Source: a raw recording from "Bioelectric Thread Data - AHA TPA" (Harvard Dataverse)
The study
The authors make bioelectric threads, fibrin threads seeded with human iPSC-derived cardiomyocytes (GCaMP6f line) and meant to carry excitation between pieces of heart tissue. One isolated, Langendorff-perfused healthy rat heart was mapped in repeated trials and received three sutures in turn; trials are not independent samples.

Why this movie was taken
It is one of the recordings of the left ventricle before suturing (inferred from the log), so no human cells are expected. No stimuli are on the recorded trigger channel. Voltage dyes are di-4-ANEPPS and RH237. Four panels show one field: raw grey at left, change at right (black-purple-orange-pale yellow). Top: long-wavelength camera, -dF/F 0-3%, bright = depolarised, much affected by motion. Bottom: green camera, dF/F 0-6.3%; per the log it also picks up di-4-ANEPPS action potentials, so heart-wide brightening is voltage, not calcium. Camera order is inferred. The movie has 409 frames of 5 ms (averaged from 1 ms), 0-2.04 s, the whole recording. Change is against a running 0.4 s baseline, lightly smoothed and damped in dim areas. Motion is not corrected, so flicker at edges and texture can be movement; glow beside tissue can be scattered light. Use of a contraction blocker is not recorded; um per pixel is unknown.

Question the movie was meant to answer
What optical activity, if any, does the unpaced heart show before a thread is sutured in, and when and where in the field?

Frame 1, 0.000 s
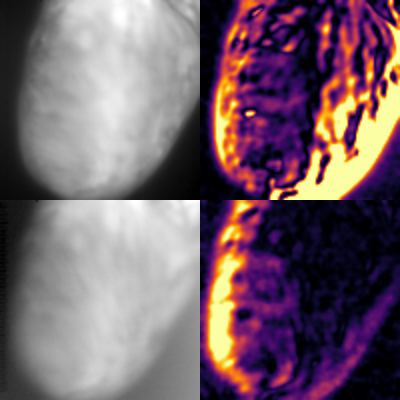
This is an isolated rat heart kept alive by Langendorff perfusion, in which oxygenated solution driven back through the aorta feeds the coronary arteries. The rounded lower end is probably the apex, and most of the visible wall should be left ventricle. Normally the sinus node sets the rhythm, the Purkinje network distributes it, and gap junctions pass depolarisation between myocytes. Sodium entry produces the upstroke, and calcium entry then triggers calcium release and contraction. Membrane-bound di-4-ANEPPS and RH237 report voltage. With no pacing and no thread yet, this recording asks what the heart does by itself, the reference against which any conduction through a suture would be judged.

The ventricle is away from its running baseline, but not in the pattern of an action potential: one lateral margin is strong in both cameras, the middle of the wall is weak, and the opposite margin saturates only in the long-wavelength channel. A uniformly depolarised ventricle should look more even, and signal that follows margins and surface texture is what a shifted wall gives. The recording therefore most likely opens with the heart displaced rather than excited. The first margin does darken in one camera and brighten in the other, as voltage would make it, but this early the running baseline is poorly defined, so that margin alone is not evidence of a beat.

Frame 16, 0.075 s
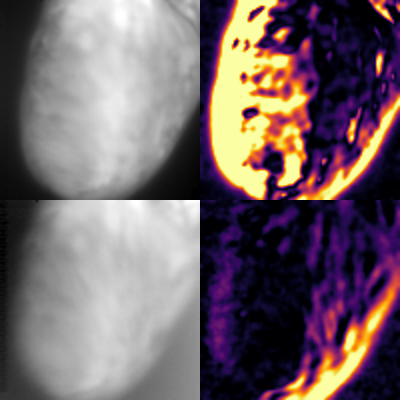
The atria probably fire while the ventricle is still electrically quiet. At 0.035 s the basal corner brightens in green for about 10 ms and brightens on the inverted long-wavelength display as well, so its fluorescence moves in opposite directions in the two cameras, as depolarisation predicts. The ventricular wall beside it does not follow. If the corner is atrium, a ventricular upstroke should come after an atrioventricular nodal delay; one flash alone cannot prove that.

Meanwhile the whole heart is moving sideways. At the margin first strong in both cameras, the long-wavelength signal climbs and spreads to mid-wall while the green signal fades; at the opposite margin the reverse happens. With the inverted long-wavelength display, fluorescence is therefore falling in both cameras on one side and rising in both on the other. A voltage-driven spectral shift should move the two cameras in opposite directions, so a shift of the wall toward the second margin fits, with the boundary along the brightest ridge of the ventricle. The movement builds smoothly over 75 ms and is already under way before the corner flashes, so it is neither a conduction front nor a response to atrial contraction.

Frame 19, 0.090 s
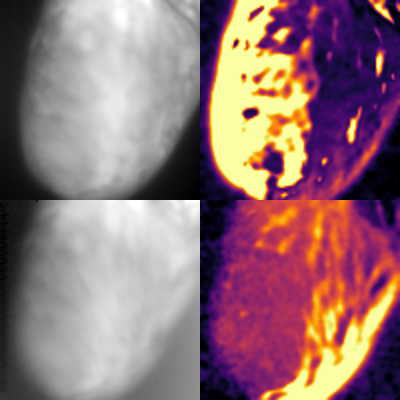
The ventricle fires a spontaneous action potential: within 5 to 10 ms the green dye signal jumps across nearly the whole wall, while the previously quiet half brightens slightly on the inverted long-wavelength display. Fluorescence thus moves in opposite directions in the two cameras, as depolarisation predicts and a simple shift of tissue does not. The upstroke begins at 0.080 s, 45 ms after the basal-corner flash, a plausible atrioventricular delay.

Activation is not quite simultaneous. The mid-wall and the apical end rise first, with the basal flank close behind, leaving a dimmer band between the early regions and a late basal and lateral rim; all have caught up 5 ms later. Two early regions suggest that Purkinje-driven excitation reaches the surface at more than one site, though 5 ms averaging cannot trace the path. By 0.090 s the signal has already dropped evenly, fitting the rapid early repolarisation that transient outward potassium current gives rat epicardium.

The persisting streaks and bright margin still mix in motion. The sideways drift runs on through the upstroke without a break, so this excitation did not start it.

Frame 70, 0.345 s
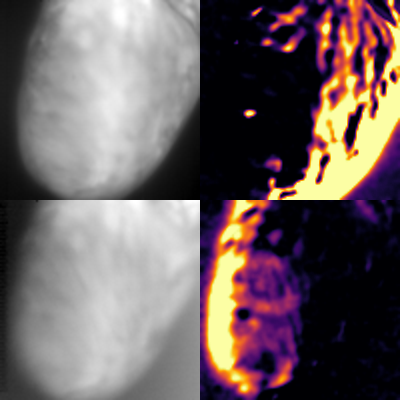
The ventricle repolarises quickly and stays electrically quiet, with no second action potential evident. By 0.130 s the green dye signal has left the mid-wall, and the faint long-wavelength brightening of the quiet half is gone too. The signal falls to about half within 10 ms of its peak and to a tenth or less in the mid-wall within about 30 ms, close to isolated rat epicardial myocytes, where half repolarisation takes about 10 ms and 90% about 46 ms because transient outward potassium current is large (PMC2862027).

The wall reaches the end of its sideways excursion near 0.135 s, then swings back as one piece and turns again near 0.315 s. The two camera patterns exchange sides, and the first margin's outline moves outward, so this is displacement, not a wave. The swing is smooth and nearly symmetrical, and it was already under way before the upstroke. Calcium-triggered shortening in rat ventricle begins within tens of milliseconds of excitation, so contraction may add a little, but it did not set this movement going. A heart rocking passively where it hangs, or moved by its perfusion, fits better.

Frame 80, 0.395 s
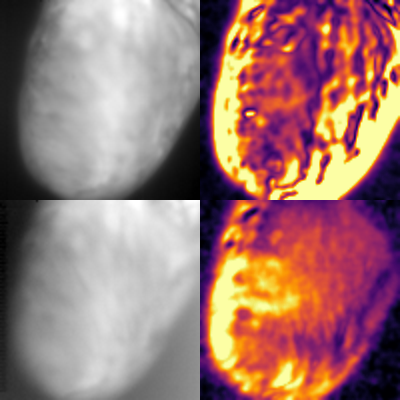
The heart runs a second atrial-to-ventricular sequence on its own. At 0.350 s the basal corner brightens briefly in green and is fading 5 ms later, with the ventricle quiet; then between 0.390 and 0.395 s the green dye signal jumps across almost the whole wall, and the quiet half brightens on the inverted long-wavelength display, so the two cameras again change oppositely, as depolarisation predicts. Flash and upstroke each come 315 ms after their predecessors, and the 45 ms lead is the same, as expected if the atria drive the ventricle through the atrioventricular node. The rate is about 190 beats per minute, slow for a rat but ordinary for an excised heart (about 4 Hz, varying widely, in PMC3984226); di-4-ANEPPS itself slows isolated hearts (PMC8222999).

Mid-wall and apical end lead again, the basal flank follows closely, and the band between the early regions and the basal and lateral rims lag, suiting delivery by the Purkinje network.

The wall turned near 0.315 s and is drifting as it did before the first beat: fluorescence falls in both cameras at the first margin, while the opposite margin brightens in green. This began before the corner flashed, so atrial pull did not start it.

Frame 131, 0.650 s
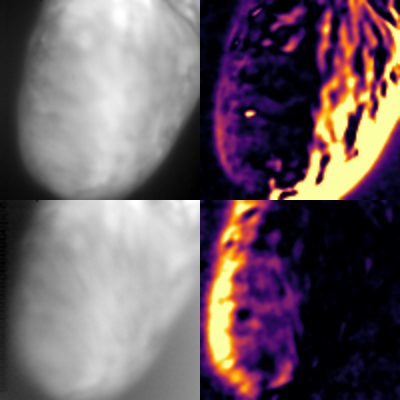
The ventricle repolarises quickly again and shows no third action potential. By 0.440 s the heart-wide green dye signal has mostly gone, within about 50 ms of the upstroke, so the brief depolarisation of the first beat is repeated.

The wall meanwhile continues a smooth sideways swing. The opposing margin patterns deepen until the wall turns near 0.505 s, then reverse by 0.650 s, with fluorescence rising in both cameras at the first margin and falling in both at the opposite one. This is displacement, and the green streaks confined to one half are not excitation.

The swing does not follow the beat. It last reached this extreme near 0.135 s, so one full swing takes about 370 ms, while the two upstrokes are 315 ms apart; the turn came about 55 ms after the first upstroke but 110 ms after the second. Contraction and relaxation should keep a steady delay after excitation, so they cannot be the main cause. Calcium released from the sarcoplasmic reticulum may still shorten the myocytes slightly beneath it. A passive rocking of the suspended heart or perfusion-driven motion fits better.

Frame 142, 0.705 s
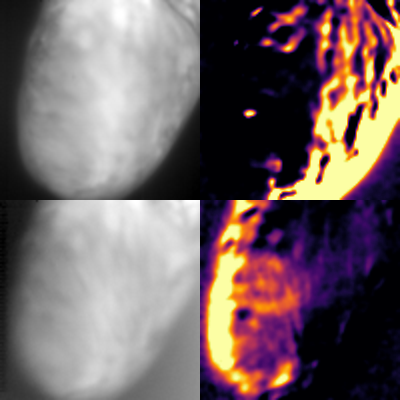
The ventricle begins a third spontaneous action potential. By 0.705 s the green dye signal has jumped above its steady 0.695 s level in the mid-wall and at the apical end, with a fainter rise across the basal half of the opposite side. The band between the early regions, the basal rim and the far lateral wall have hardly begun, as in the earlier beats, so a repeatable Purkinje-fed entry pattern is likely. The opposite long-wavelength change is barely evident yet. Coming about 310 ms after the second upstroke, this beat makes the rhythm look regular.

At 0.660 s, 45 ms earlier, the basal corner flashes in green and brightens on the inverted long-wavelength display, its third flash ahead of a ventricular beat at the same lead. That repeatability makes movement or noise unlikely and favours atrial depolarisation followed by atrioventricular nodal delay, though the corner's anatomy is inferred.

The wall is almost still from 0.670 to 0.695 s because it is at the end of a swing, turning near 0.690 s. The second beat began in mid-swing, so the movement is not locked to excitation.

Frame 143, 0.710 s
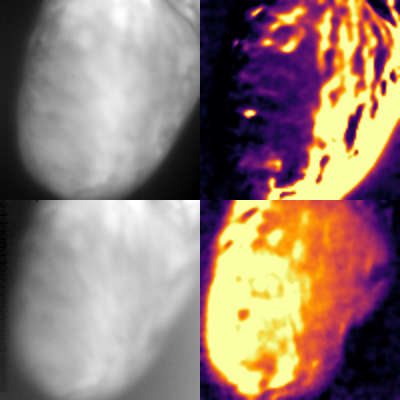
The ventricle completes its third spontaneous depolarisation: within 5 ms the green dye signal rises across essentially the whole visible wall, and the quiet half, nearly blank before, now brightens faintly on the inverted long-wavelength display. This opposite fluorescence change, missing in the last frame, confirms an action potential. The existing streaks strengthen almost in place, so motion adds little over this step.

The band between the early mid-wall and apical regions has largely caught up, as has the previously dark half. Sodium current and gap junctions can carry excitation only a few millimetres along rat epicardium in 5 ms, so near-simultaneous recruitment suggests the Purkinje network delivers it to several sites, with short cell-to-cell spread filling the gaps. The half that saturates was already brighter and hits the display limit; this need not mean larger action potentials. The weak far lateral rim may activate late, but wall curvature and dim-area damping could explain it.

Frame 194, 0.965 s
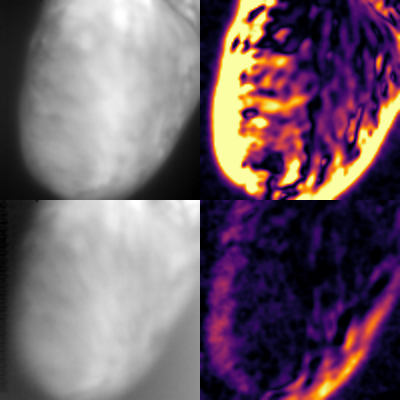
The ventricle repolarises for a third time and then stays electrically silent. By 0.750 s, some 45 ms after the upstroke began, the green dye signal has cleared from half the wall and faded across mid-wall, and the faint long-wavelength brightening has gone too. The first margin keeps green signal longest, but the wall's displacement toward that side, already present before the beat, explains it without slow repolarisation.

The wall swings toward the opposite margin, turns near 0.885 s, and by 0.965 s is moving back. The mid-wall stays dark in green, so no fourth action potential has begun; the established rhythm predicts one near 1.015 s.

After this upstroke the wall moves in the direction it took before the first two, so the same electrical event is followed by opposite movements. Extremes near 0.135, 0.505 and 0.885 s put the swing's period near 375 ms, against 310 to 315 ms between beats, so mechanics slips steadily against excitation. Contraction and relaxation cannot produce that. The heart is probably rocking passively on its support, or being moved by perfusion, while its own shortening stays small.

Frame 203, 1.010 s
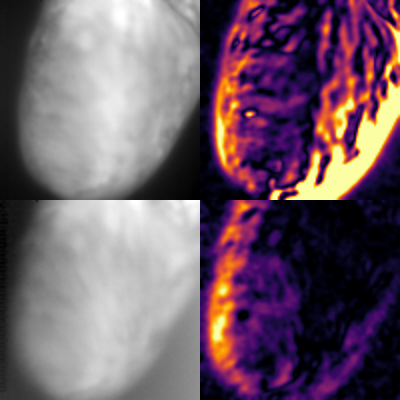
The heart probably fires its atria while the ventricle waits. At 0.970 s the basal corner brightens briefly in green and is nearly dark again by 0.980 s, while the wall beside it stays quiet. This is the fourth such flash, 310 ms after the one at 0.660 s, matching the ventricular beat interval, and it also brightens on the inverted long-wavelength display, so noise is an unlikely cause. If the corner is atrial, slow calcium-dependent conduction through the atrioventricular node would account for the 45 ms lead seen each time, and the next ventricular upstroke should come near 1.015 s.

By 1.010 s no such upstroke has appeared: green signal creeps up over the first margin's half only, and the other stays dark. The wall is drifting toward the first margin, with fluorescence rising in both cameras there and falling in both at the opposite one. This is the reverse of the drift before the second beat, so neither atrial contraction nor ventricular filling, which should act the same way each cycle, explains it; a swing running on its own period does.

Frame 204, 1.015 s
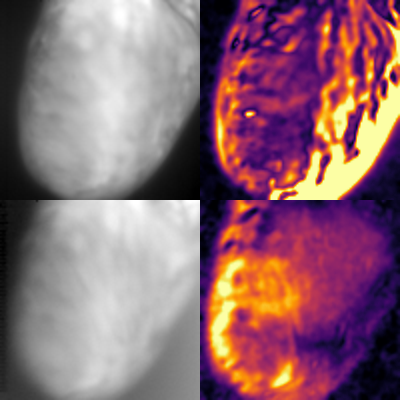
The ventricle fires its fourth spontaneous action potential, at the time predicted from the basal-corner flash. Within 5 ms the green dye signal jumps across most of a wall that was nearly dark, including the half where motion contributes little. The mid-wall also brightens on the inverted long-wavelength display, so the opposite fluorescence changes again indicate depolarisation.

The mid-wall and apical end lead, the basal flank follows, and the band between the early regions and the basal and lateral rims lag. This repeats the earlier beats. The band also brightens less in the long-wavelength channel, so its delay is probably electrical, consistent with separate Purkinje-fed entry sites joined by cell-to-cell spread. In the mouse left ventricle, Purkinje-to-myocyte junctions are richest at about 25% and 60% of the way from apex to base (PMC7957598), which would suit two early regions.

The upstroke comes 310 ms after the third and 45 ms after the corner flash. Four flash-to-upstroke pairings at that one lead strongly support atrial excitation conducted through the atrioventricular node, and hence a supraventricular rhythm, though the corner's anatomy remains inferred.

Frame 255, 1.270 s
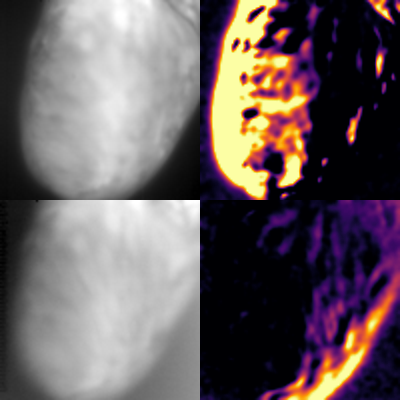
The ventricle repolarises, and the atria are probably starting the next cycle. By 1.060 s, 45 ms after the upstroke, the green dye signal has left one half of the wall and faded across mid-wall, and the long-wavelength brightening of mid-wall is gone. Four short depolarisations in a row suggest stable repolarisation in this heart.

The wall turns near 1.070 s and swings toward the opposite margin until about 1.265 s, with fluorescence moving the same way in both cameras at each margin. The swing keeps its period of about 375 ms but is now roughly a quarter smaller than at the start. A pump would be expected to keep driving the heart at constant strength, so a movement that dies away fits passive rocking after a disturbance better.

At 1.270 s the basal corner brightens in green, dark at 1.230 s, while most of the ventricle stays quiet. Coming 300 ms after the last flash, when the wall is nearly motionless at its turning point, it cannot be displacement and supports recurring atrial depolarisation. If atrioventricular delay holds at 45 ms, the ventricle should fire near 1.315 s.

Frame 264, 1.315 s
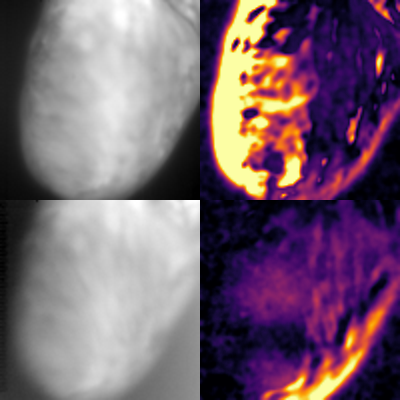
The ventricle fires its fifth spontaneous action potential, probably conducted from the atria. The basal corner's green dye signal has dimmed by 1.280 s; mid-wall and apex then jump by 1.315 s, 45 ms after the flash and 300 ms after the fourth beat. A fifth flash-to-upstroke pairing at the same lead makes atrial depolarisation with atrioventricular nodal delay the best reading, though the corner's anatomy is unconfirmed. The shorter interval appears in both the flash and the upstroke, as atrial control predicts.

The wall has just passed its turning point and moves only slowly between flash and upstroke. Mid-wall and apex again lead the band between them, the basal rim and the far lateral rim, supporting a repeatable Purkinje-fed pattern.

From about 1.300 s the opposite lateral margin toward the apex brightens gradually on the inverted long-wavelength display, before the upstroke. The first margin fades there at the same time and green shows no matching rise, so this is the wall starting its swing back, not tissue firing first.

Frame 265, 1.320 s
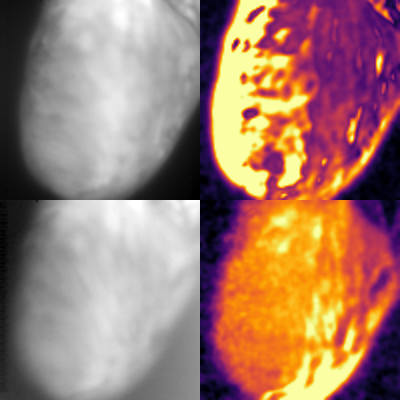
The ventricle completes its fifth depolarisation: within 5 ms the green dye signal climbs steeply across the whole visible wall, and the nearly blank half brightens on the inverted long-wavelength display. The tissue outlines stay in place, so the step is almost purely electrical. The band between the early mid-wall and apical regions has caught up and now nearly matches them. Such fast filling again suggests several Purkinje-fed sites joined by short gap-junction spread. The basal lateral flank is slightly weaker but has reached its own peak too, so it is not still waiting to activate.

The basal corner hardly joins in. It stays almost dark in green although its raw fluorescence is strong, so dim-area damping is unlikely to hide a signal. Tissue that flashes 45 ms before the ventricle and is nearly silent during its upstroke is probably atrium, electrically separated by the fibrous atrioventricular ring; the trace of signal left there can be scattered ventricular light. This strengthens the supraventricular reading.

The opposite margin's long-wavelength jump at this step is depolarisation added to the wall's slower movement.

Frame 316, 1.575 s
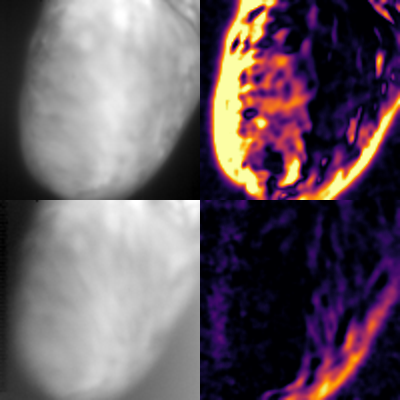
The ventricle repolarises after its fifth action potential and remains electrically silent, while the heart's sideways swing runs independently of its excitation. By 1.360 s, about 45 ms after the upstroke, the heart-wide green dye signal has largely gone; the remaining signal at the margins reflects displacement. No sixth action potential is evident by 1.575 s, and the established rhythm predicts one near 1.62 s.

By 1.360 s the wall is already halfway through its swing back, which began near 1.265 s, some 50 ms before this upstroke. Tissue cannot relax from a contraction that has not been triggered, so relaxation is excluded as the cause here. The wall turns near 1.450 s and is moving toward its pre-beat position by 1.530 s, before atrial activity is expected. The period is still about 375 ms and the excursion keeps shrinking, which fits a passively rocking heart better than a steady pump.

The basal corner shows no clear flash by 1.575 s, when one is roughly due, so the next atrial-to-ventricular pairing is still unconfirmed.

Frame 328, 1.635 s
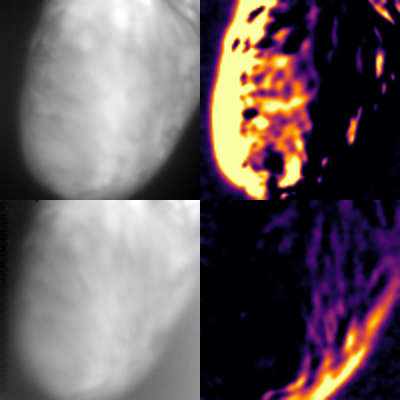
The atria probably fire late in this cycle, and the ventricle waits for them. The basal corner brightens in green at 1.595 s and is nearly dark again by 1.605 s, while the mid-wall stays dark. This flash comes about 325 ms after the last, against 300 to 315 ms before. The ventricle has still not fired at 1.635 s, at least 320 ms after its fifth upstroke, so my prediction of 1.62 s was too early. A ventricular delay following a late flash is what atrial control predicts, with slow conduction through the atrioventricular node setting the lag; if that lag is again about 45 ms, the sixth upstroke should come near 1.640 s. Small variation in sinus pacemaker rate could explain the longer cycle.

The wall's drift, with fluorescence again moving the same way in both cameras at each margin, is under way before the flash and ends near 1.630 s, about 365 ms after the previous extreme of the same kind. Atrial contraction therefore did not start it; it is the next half of the same slow, fading swing, which the late atrial discharge did not postpone.

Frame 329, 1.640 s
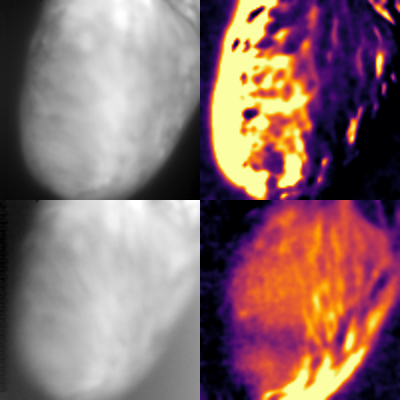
The ventricle fires its sixth spontaneous action potential, 325 ms after the fifth and 45 ms after the late basal-corner flash, as atrial control predicted. Within 5 ms the green dye signal jumps across most of a wall that was largely dark, while mid-wall and much of the quiet half brighten on the inverted long-wavelength display. The tissue outlines hold still, so the step is electrical. Because the flash and the ventricle were delayed by about the same amount, the 45 ms lead is better explained by atrioventricular nodal conduction than by two independent rhythms, although the corner's atrial identity is still inferred. That corner again stays dark while the ventricle depolarises.

Mid-wall and apical end lead once more, and the band between them lags in green and changes less in the long-wavelength channel. The longer cycle therefore left the activation sequence unchanged, consistent with a slower atrial pacemaker feeding the same Purkinje entry sites rather than a ventricular ectopic beat.

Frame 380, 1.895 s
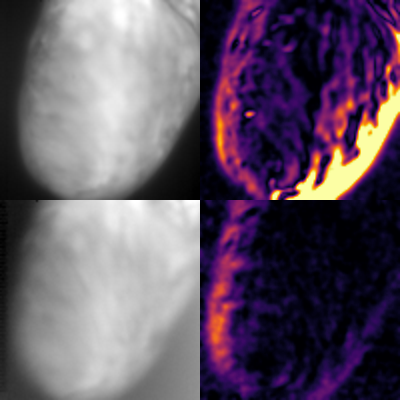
The ventricle repolarises after its sixth action potential and stays electrically quiet, while the heart as a whole swings to a rhythm other than its own. By 1.680 s, 40 ms after the upstroke, the heart-wide green dye signal has largely gone, so the longer preceding cycle did not visibly prolong depolarisation. The green signal that later lines the first margin comes with displacement.

The wall leaves its extreme near 1.630 s, reaches the other near 1.825 s and is drifting back by 1.895 s. Extremes on one side near 0.135, 0.505, 0.885, 1.265 and 1.630 s, and on the other near 0.315, 0.690, 1.070, 1.450 and 1.825 s, repeat about every 377 ms, whereas heartbeats come every 300 to 325 ms. Motion therefore slips through every phase of the cardiac cycle, which rules out contraction and relaxation as its main cause. Its excursion has fallen by about a third and its period has not changed, the behaviour of a weight swinging freely and losing energy, so the heart is probably rocking on its cannula; a drive from the perfusion is less likely.

No seventh upstroke is evident. The basal corner is dark at 1.895 s, so the next atrial discharge is not yet seen.

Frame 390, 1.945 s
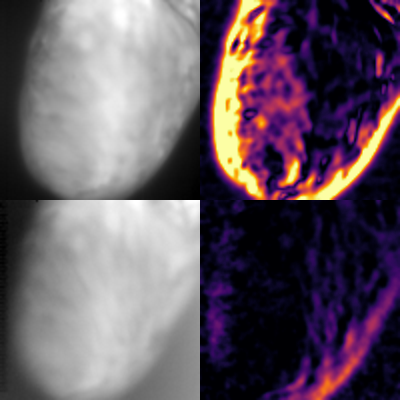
The atria probably discharge again, and the ventricle waits through atrioventricular nodal delay. The basal corner brightens in green at 1.905 s, is much fainter by 1.910 s and dark by 1.920 s, while the mid-wall stays silent. This flash comes 310 ms after the last, so the presumed atrial pacemaker has returned to its usual interval after the single 325 ms cycle. Such a brief variation is compatible with a sinus rhythm. If the 45 ms lead holds, a seventh ventricular upstroke should come near 1.950 s; none has appeared by 1.945 s.

Meanwhile the wall keeps drifting: fluorescence falls in both cameras at the first margin and rises in both at the opposite one. The long-wavelength brightening of the half beside the first margin builds over tens of milliseconds without green signal, so it is displacement, not early excitation. This drift began near 1.825 s, 80 ms before the flash, and continues well after it, whereas the previous one was nearly over 20 ms after its flash. It follows the heart's own slow swing, not atrial pull.

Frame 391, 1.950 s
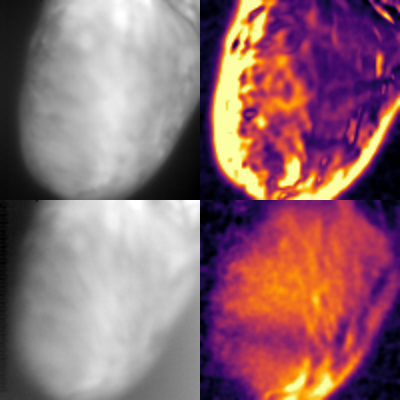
The ventricle fires its seventh spontaneous action potential, exactly when the basal-corner flash predicted: 45 ms after that flash and 310 ms after the sixth upstroke. Within 5 ms the green dye signal jumps across a wall that was almost dark, and the mid-wall and quiet half brighten together on the inverted long-wavelength display, while outlines stay in place. The basal corner remains almost dark again, as expected of atrial tissue insulated from the ventricle. The lead has now held for all seven beats, through the late cycle and this return to the usual interval, so atrioventricular conduction remains the best explanation.

Mid-wall and apical end lead, with the basal flank close behind and the band between the early regions and the basal and lateral rims last. The band is also weaker in the long-wavelength channel. This order appears whether the wall was nearly still or drifting before the beat, so displacement is unlikely to create it; repeatable Purkinje delivery is probable. Seven upstrokes average about 312 ms apart, near 192 beats per minute.

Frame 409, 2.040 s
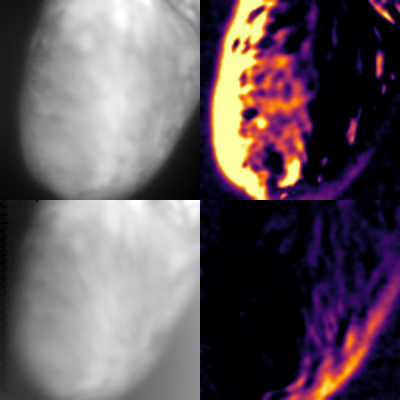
The ventricle repolarises from its seventh beat and ends the recording electrically quiet. The green dye signal has more than halved in the mid-wall by 1.965 s and is mostly gone by 1.980 s, and the long-wavelength brightening of the quiet half disappears with it. This steep early fall fits dominance of outward potassium current in rat epicardium, where isolated myocytes reach half repolarisation in about 10 ms (PMC2862027). The basal wall keeps a faint green signal until about 1.995 s; it may repolarise last, but residual displacement could also explain this.

The wall reaches its last extreme near 2.025 s, and faint long-wavelength signal at the opposite margin by 2.040 s may mark its return. This turn comes about on time for a 377 ms swing that has lost roughly half its strength, so passive rocking of the heart remains the best explanation.

Before suturing, then, this heart shows seven spontaneous, near-simultaneous ventricular activations, probably atrially driven. Any later conduction through a thread must be distinguished from this intrinsic rhythm.

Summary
The isolated, perfused rat heart runs its own rhythm. Its ventricle fired seven action potentials, with upstrokes beginning near 0.080, 0.395, 0.705, 1.015, 1.315, 1.640 and 1.950 s, about 312 ms apart (roughly 192 beats per minute). Before every one, a basal corner that is probably atrium brightened 45 ms earlier, consistent with atrioventricular nodal delay.

Each time, the visible wall depolarised within about 10 ms. Mid-wall and apical end led, the basal flank followed closely, and the band between the early regions and the basal and lateral rims lagged, as expected if Purkinje fibres feed several sites and gap junctions fill the gaps. The dye signal halved about 10 ms after its peak and largely faded within 30-50 ms, fitting rat epicardium, where outward potassium current leaves little plateau (PMC2862027).

The whole heart also swung smoothly from side to side with a period of about 377 ms, losing roughly half its excursion over the recording. The swing slipped steadily against the beat, so it is probably passive rocking. Contraction itself is barely visible: a slight twist and less than 0.1% shortening across the wall, 15-40 ms after each upstroke.

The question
The movie answers this clearly for whether and when the ventricle is active, and partly for where activity starts. Without pacing or thread, the ventricle shows seven regular, heart-wide voltage activations. The steps at 0.080-0.085, 0.395-0.400, 0.705-0.710, 1.015-1.020, 1.315-1.320, 1.640-1.645 and 1.950-1.955 s show them; the two cameras change oppositely, as depolarisation predicts. Mid-wall and apex lead, best seen at 1.015 s.

The slow margin patterns at 0.000, 0.650, 1.635 and 2.040 s are displacement. An atrial origin is inferred from the corner flashes at 0.035, 0.350, 0.660, 0.970, 1.270, 1.595 and 1.905 s, which also change oppositely in the two cameras. Sampling at 5 ms cannot trace conduction paths.

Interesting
The basal corner flashes before all seven ventricular beats and is nearly silent during their upstrokes. Flash intervals and beat intervals match one for one (315, 310, 310, 300, 325, 310 ms), including the late cycle at 1.595 and 1.640 s. This suggests atrial control with stable atrioventricular conduction. In another recording of this heart, a separately outlined lobe beside the base, probably an atrial appendage, flashes 50-55 ms before each beat. Confidence in the coupling is high, and in the anatomy fairly high. An atrial electrogram, or pacing the corner, would test it.

Mid-wall and apex precede the band between them in every beat. Separate Purkinje breakthroughs are probable; in mouse left ventricle, Purkinje junctions are richest at two levels between apex and base (PMC7957598). Slow conduction or tissue depth could imitate them; confidence is moderate. The original 1 ms data with motion correction, then epicardial electrodes, would help.

The swing's steady period and fading excursion point to a heart rocking freely on its cannula, not to contraction; another recording of this heart swings at nearly the same period while beating faster. Confidence that the beat does not drive it is high; that it is free rocking, moderate. Steadying the heart, or a brief pump stop, would test it. The tiny shortening could mean a contraction blocker or a weak heart; ventricular pressure would tell.

